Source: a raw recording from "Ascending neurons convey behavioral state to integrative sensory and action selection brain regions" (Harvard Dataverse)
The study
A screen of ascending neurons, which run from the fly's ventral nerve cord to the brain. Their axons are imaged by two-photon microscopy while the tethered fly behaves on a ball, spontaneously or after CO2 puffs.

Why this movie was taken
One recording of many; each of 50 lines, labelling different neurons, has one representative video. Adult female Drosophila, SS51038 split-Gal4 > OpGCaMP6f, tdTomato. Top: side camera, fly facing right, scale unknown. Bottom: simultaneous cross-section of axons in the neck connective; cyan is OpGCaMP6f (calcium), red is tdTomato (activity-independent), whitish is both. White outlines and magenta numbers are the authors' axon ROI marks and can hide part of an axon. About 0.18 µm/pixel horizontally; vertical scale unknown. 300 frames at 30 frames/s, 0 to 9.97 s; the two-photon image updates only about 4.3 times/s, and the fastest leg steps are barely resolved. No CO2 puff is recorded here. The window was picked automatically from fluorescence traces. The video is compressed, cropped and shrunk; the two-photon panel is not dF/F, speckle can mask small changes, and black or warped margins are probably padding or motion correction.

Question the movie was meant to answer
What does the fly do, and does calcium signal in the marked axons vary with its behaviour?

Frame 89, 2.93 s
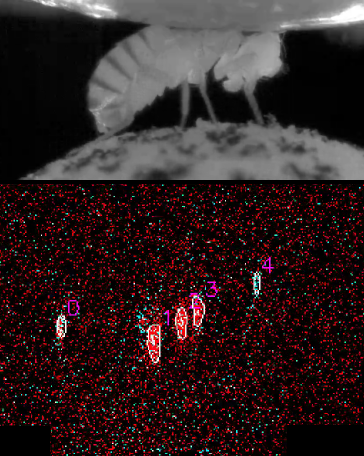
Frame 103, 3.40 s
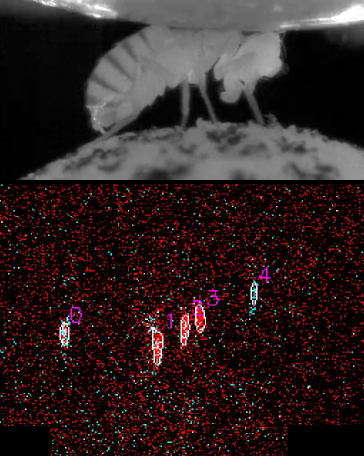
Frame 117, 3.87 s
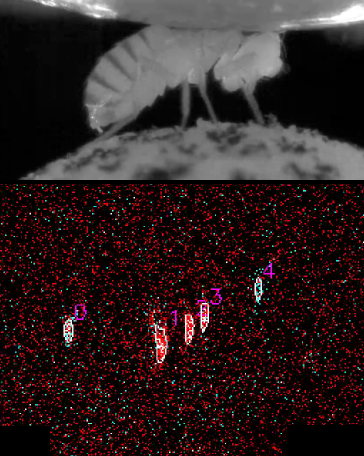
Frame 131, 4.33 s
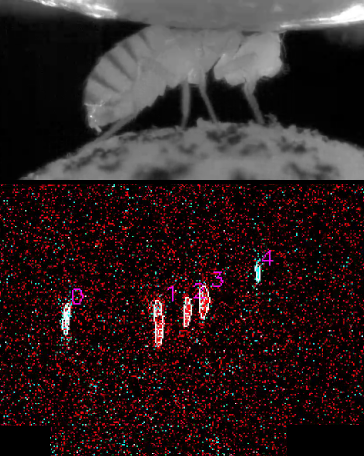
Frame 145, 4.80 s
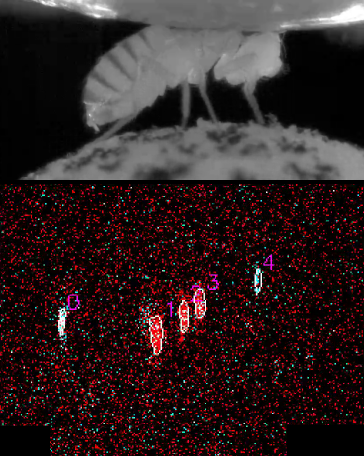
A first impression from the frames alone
Axons 0 and 4 climb to a plateau that outlasts single movements, possibly integrating repeated proboscis extensions. Frames: axons 0 and 4 are dim for about the first 2.5 s. GCaMP then climbs from about 3 to 4.9 s, without matching tdTomato, and stays at about twice its starting level through rest and three more extensions, while axons 2 and 3 stay mostly tdTomato. Similar connective positions were dim early and bright later. Inference: besides the postural or slow-state explanations in the notes, a leaky or saturating accumulation of extension events would also rise over successive extensions and persist between them. Against it, no step is seen after the third to fifth extensions. One transition cannot separate accumulation from the abdomen lift or from a change of state.

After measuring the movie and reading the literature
Two fly neck axons brighten once, then hold
In one fly, calcium signal in two of five marked nerve fibres running from body to brain rose once, around when the hind legs stopped and the abdomen lifted, and showed no detectable further rise at the next two mouthpart extensions, so this excerpt gives no support for a running count; the cause is untested.

What could not be tested comes first. This is one transition in one fly; no second recording of the line exists here, and the four other movies label different neurons. Rest, posture and extension number cannot be pulled apart causally.

What is seen: the fly stands still, works its hind legs near the abdomen tip from about 0.67 to 2.5 s, stops, lifts its abdomen and stays quiet except for proboscis extensions near 0.5, 3.0, 5.4, 7.4 and 9.5 s. Two of five marked axons brighten. Axon 0 cyan rises from 19±11 to 64±13 with tdTomato unchanged; axon 4 doubles in cyan but gains only 1.32-fold in green. All 12 cyan thresholds show the rise; in green, 25 of 25 late volumes exceed every early one for axon 0, but only 16 of 25 for axon 4. Sham boxes are flat.

The counter is not supported. The third and fourth extensions, 2 of 2 testable after the rise, add no detectable signal in either axon; axon 0 declines over rest gaps (75, 65, 55). Evidence the other way: a count saturating at two fits fairly well, and axon 4 green shows a weak step at the first extension (z=1.3-2.5) and a poorly fixed onset. Early saturation is therefore unlikely but open.

My reading is one sustained change of state or posture. Its cause is inference. A step at the end of leg movement fits best for axon 0 and, at tau 0.7 s, for axon 4, but a step at the second extension fits nearly as well. Abdomen area adds nothing beyond the step, yet the two correlate 0.91. Most awkward, both axons were dim while the legs were still at 0-0.6 s, so rest needs an unseen earlier bout, or posture matters.

Could processing produce it? Compression, contrast and thresholding change the ratio but would not selectively raise two axons while shams stay flat. Volumes are single, not averaged by me. A focus shift remains possible for axon 4. Excerpting matters more: the window was chosen from fluorescence traces, which favours including a change, and it hides what preceded 0 s.

The nearest paper opened is the source, PMC10076225: it describes rest neurons (SS27485) and extension-integrating neurons (SS31232). The first reader's idea restates the latter in a line where this excerpt speaks against it. SS51038 is unnamed in the text returned, but captions imply its traces are plotted. Little is left as new.

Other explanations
1. Accumulation of proboscis extensions (first reader), about 0.1. Seen for: the rise overlaps extension 2; a count saturating at two fits (leave-one-out R2 0.53-0.61); axon 4 green has a weak positive step at extension 1 (z=1.3-2.5) and, if tau is 1.5 s, a weaker one at extension 2 (z=1.7). Seen against: cyan steps at extensions 1-4 are -1±9, 51±8, -8±9, -10±9 (axon 0) and 10±8, 35±7, -3±7, 2±7 (axon 4); none of the third- or fourth-extension steps is positive beyond z=0.7, and axon 0 green is negative at the third (z to -3.5). Early saturation is not excluded.
2. Abdomen or hind-leg posture, about 0.3. For: the lift overlaps the rise, and the low abdomen could explain the dim still start; abdomen alone gives leave-one-out R2 0.56-0.60 and 0.34-0.56. Against: no added fit beyond the step; within the first 2.5 s it correlates weakly or inconsistently (0.29 and 0.37; -0.13 and -0.47). Hind-leg joint angles were not measured.
3. Focus, motion or display artefact, about 0.08. For: weak axon 4 tdTomato, single transition, tissue displaced at each extension. Against: flat axon 0 tdTomato, flat shams, matched heights.
4. Response to the single second extension, about 0.05. Against: levels during vs between late extensions are 63 vs 64 and 80 vs 81; the signal outlasts the movement by 6 s.
Remaining about 0.02: something not considered.

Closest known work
Nearest: PMC10076225 (opened). PE-ANs (SS31232) ramp over extension trains, plateau on average by the seventh extension and fit best with a window above 10 s; rest ANs (SS27485) follow resting. Same: method, laboratory, extensions at rest, sustained signal. Differs: another line; here one rise with no detectable step at extensions 3 and 4. The paper's trains need at least 3 extensions of at least 1 s less than 3 s apart; mine last about 0.7-0.8 s at my threshold, longer at the base, so the match is approximate.
PMC9605690 (passages): few descending neurons encode resting; differs, descending.
PMC11446846 (passages): ascending BRK neurons are active during grooming; differs, axons 0 and 4 are dim then.
PMC12222017 (passages): no SS51038 passage returned.
Left as new: at most the description of this line's pair in this excerpt, probably already in the authors' plots.

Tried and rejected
- Extension counts (leak 5, 10, 20 s; perfect; saturating at two) and single-extension regressors: only the saturating count came near, and it is confounded with the end of leg movement.
- Separating end of leg movement from second-extension onset by timing: failed, fits nearly equal.
- Separating step from abdomen: favours the step, but correlation 0.91 and n=1.
- First box measure pinned axon 4 at the search edge and included outlines; replaced by label tracking.
- Plain quiet without assuming earlier activity: fits poorly.
- SS29633, whose fly also extends its proboscis, is another line; only a crude white-pixel count was made.

